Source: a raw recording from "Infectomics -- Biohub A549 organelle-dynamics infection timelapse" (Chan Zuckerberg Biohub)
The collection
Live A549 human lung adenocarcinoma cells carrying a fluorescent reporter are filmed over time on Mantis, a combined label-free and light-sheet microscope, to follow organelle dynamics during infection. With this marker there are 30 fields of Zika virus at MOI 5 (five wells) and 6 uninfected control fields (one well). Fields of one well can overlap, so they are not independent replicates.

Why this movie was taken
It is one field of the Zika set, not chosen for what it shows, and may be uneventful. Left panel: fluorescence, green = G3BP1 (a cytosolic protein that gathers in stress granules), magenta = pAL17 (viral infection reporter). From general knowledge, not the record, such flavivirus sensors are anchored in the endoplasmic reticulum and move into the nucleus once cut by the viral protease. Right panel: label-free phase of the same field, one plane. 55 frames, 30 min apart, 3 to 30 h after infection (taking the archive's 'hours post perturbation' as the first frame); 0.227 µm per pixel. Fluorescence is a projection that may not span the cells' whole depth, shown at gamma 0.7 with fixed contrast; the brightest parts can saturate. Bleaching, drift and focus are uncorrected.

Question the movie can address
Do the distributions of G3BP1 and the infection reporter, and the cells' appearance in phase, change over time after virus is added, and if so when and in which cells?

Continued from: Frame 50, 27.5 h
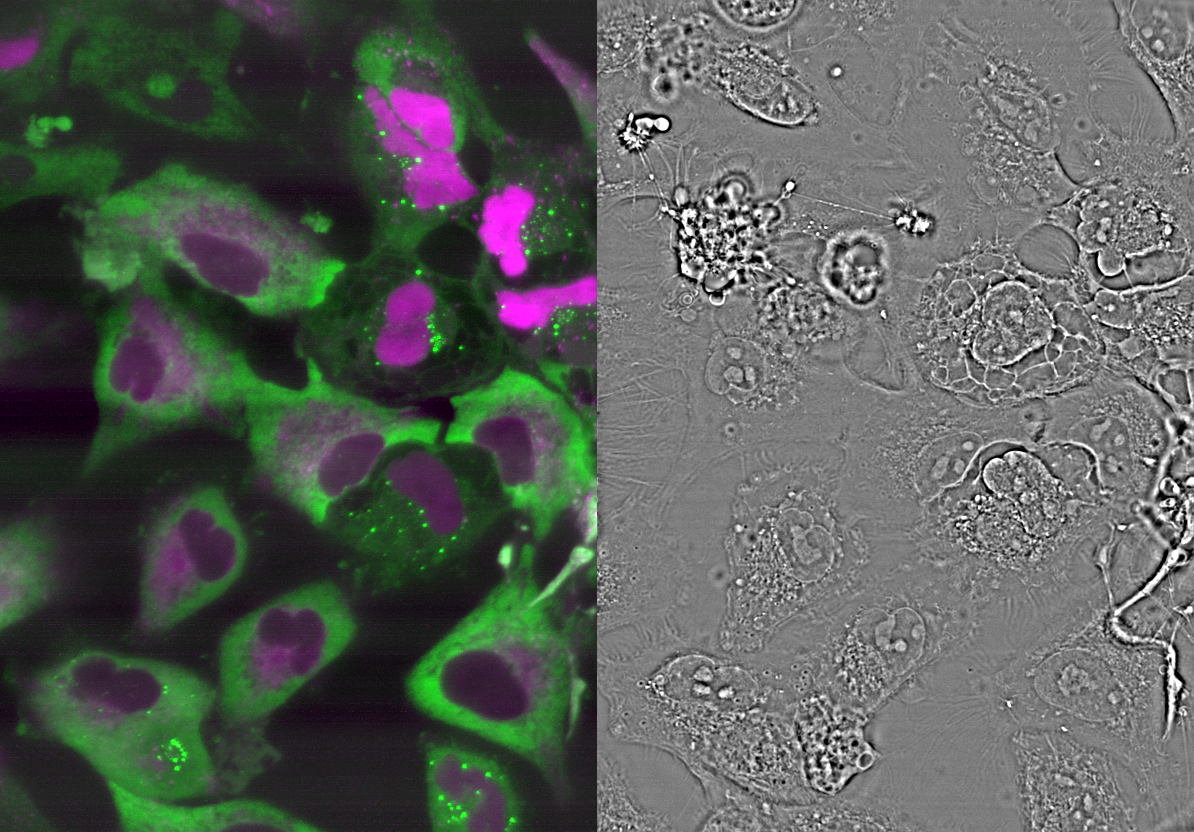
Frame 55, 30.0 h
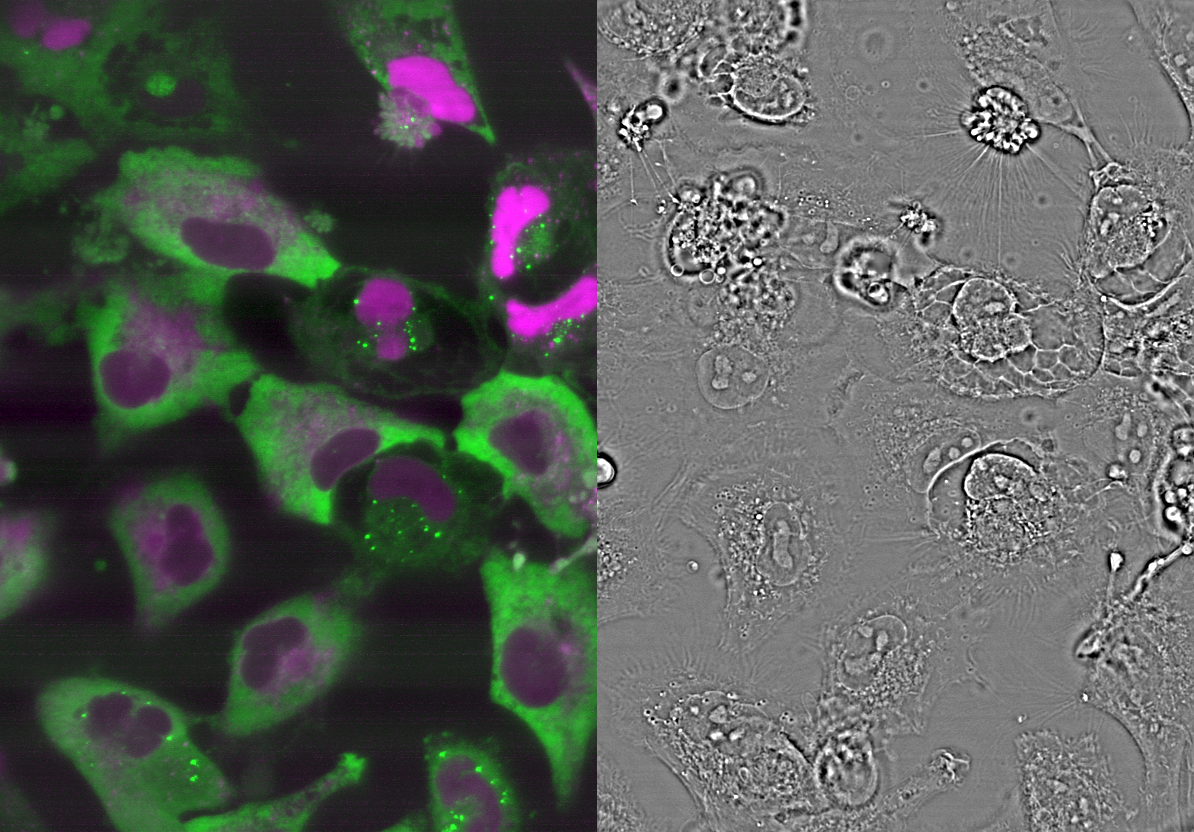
One of the two touching, strongly reporter-positive upper cells probably dies at the very end. It is still spread, with G3BP1 granules, at 29.5 h, but by 30.0 h it has become a blebbing cluster ringed by retraction fibres. It loses its nuclear reporter while G3BP1 remains, matching the earlier apoptosis-like collapses; its neighbour keeps an intact bright nucleus, so death is not synchronous even between touching cells.

The vacuolated second candidate stays attached. Its nucleus has been dumbbell-shaped since about 21.5 h, with the G3BP1 patch in its waist; from 29.0 h the lower lobe shrinks and pales while the upper lobe stays large, so it is no longer a stable pinch. Pressure from the patch or vacuoles could do this, as could early nuclear breakdown. The granular cell below the paired daughters bends its nucleus into a crescent again, so that deformation recurs.

Dim-nucleus cells with diffuse G3BP1 stay intact and motile. Across the movie, granules usually precede collapse by hours, but with variable delay, so viral stress is a plausible, unproven cause.

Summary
These A549 cells begin with diffuse G3BP1 and reporter mainly in perinuclear haze and puncta; infected cells probably then pass, at different times, through viral protease activity, stress and death. Nuclear reporter rises from about 7 to 8 h in two cells and becomes intense in several by 17 h, as expected if protease frees the sensor. G3BP1 condenses into granules within 30 min, first at 9.0 h, then in the second candidate at 13.5 h and the binucleate cell at 15.5 h, while the cytosol dims. Double-stranded RNA sensing through PKR or RNase L could cause this. Vacuoles appear by 17.5 h and enlarge, and perinuclear G3BP1 patches build beside several bright nuclei. From 17.5 h, several stressed cells collapse suddenly into blebs and lose nuclear reporter, resembling apoptosis; one lower cell instead loses most G3BP1 and reporter by 26.5 h, suggesting membrane rupture. Several dim-nucleus cells stay granule-free and motile to 30 h. Division continues throughout, from 4.5 to 20 h, even in bright-nucleus cells, so abrupt rounding alone does not mean damage.

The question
The movie answers partly. All three readouts change, asynchronously and in a subset of cells: nuclear reporter rises from about 7 to 8 h, G3BP1 granules form from 9.0 h, and vacuoles and lasting bleb-like collapse appear in phase from about 17.5 h. The 3.0, 9.5, 17.5, 22.5 and 30.0 h frames show the sequence. Reporter usually rises before granules, but cells at 19.5 and 23.5 h form granules with moderate or dim nuclei. In two uninfected fields of the same experiment nuclei stay near baseline apart from rare outliers, and in the frames examined G3BP1 stays diffuse and the cells grow crowded; a Zika field from another well shows bright nuclei, granules, vacuoles and collapse too. This ties the changes to added virus, though the uninfected fields share one well. Cause within each cell remains unproven: there is no independent infection marker, baseline nuclear signal varies, some cells carry almost no reporter, the brightest nuclei saturate, and some cells cross the edge.

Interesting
G3BP1 gathers in a patch beside or within indented, bright nuclei (9.5, 17.5, 30.0 h), and one nucleus becomes dumbbell-shaped around it by 21.5 h. A similar patch forms by 20.5 h in a cell with almost no reporter. It may mark viral replication regions: in Zika-infected Huh7 cells G3BP1 colocalises with double-stranded RNA (PMC6613768). The patch is clear, its identity uncertain; co-stain for double-stranded RNA, NS3 and G3BP1, with electron microscopy.

The very large flat cell forms granules at 10.0 h, nearly clears them by 11.5 h and rebuilds them at 14.5 h. PKR and GADD34 may compete. I am sure of the cycle, in one cell only; image more often with a translation reporter, then inhibit PKR or deplete GADD34.

Granules here are common, whereas only about 10% of Zika-infected Huh7 cells had stress granules at 24 h (PMC6613768). Cell type, added G3BP1 or RNase L-dependent bodies, which A549 cells form in response to double-stranded RNA (PMC7008361), could explain this. Reporter and granules are also loosely coupled: the second candidate's nucleus brightens hours before granules, whereas the cell with nuclear rods forms granules while dim. Stain tracked cells for viral RNA and phospho-eIF2α, and test RNase L knockouts.

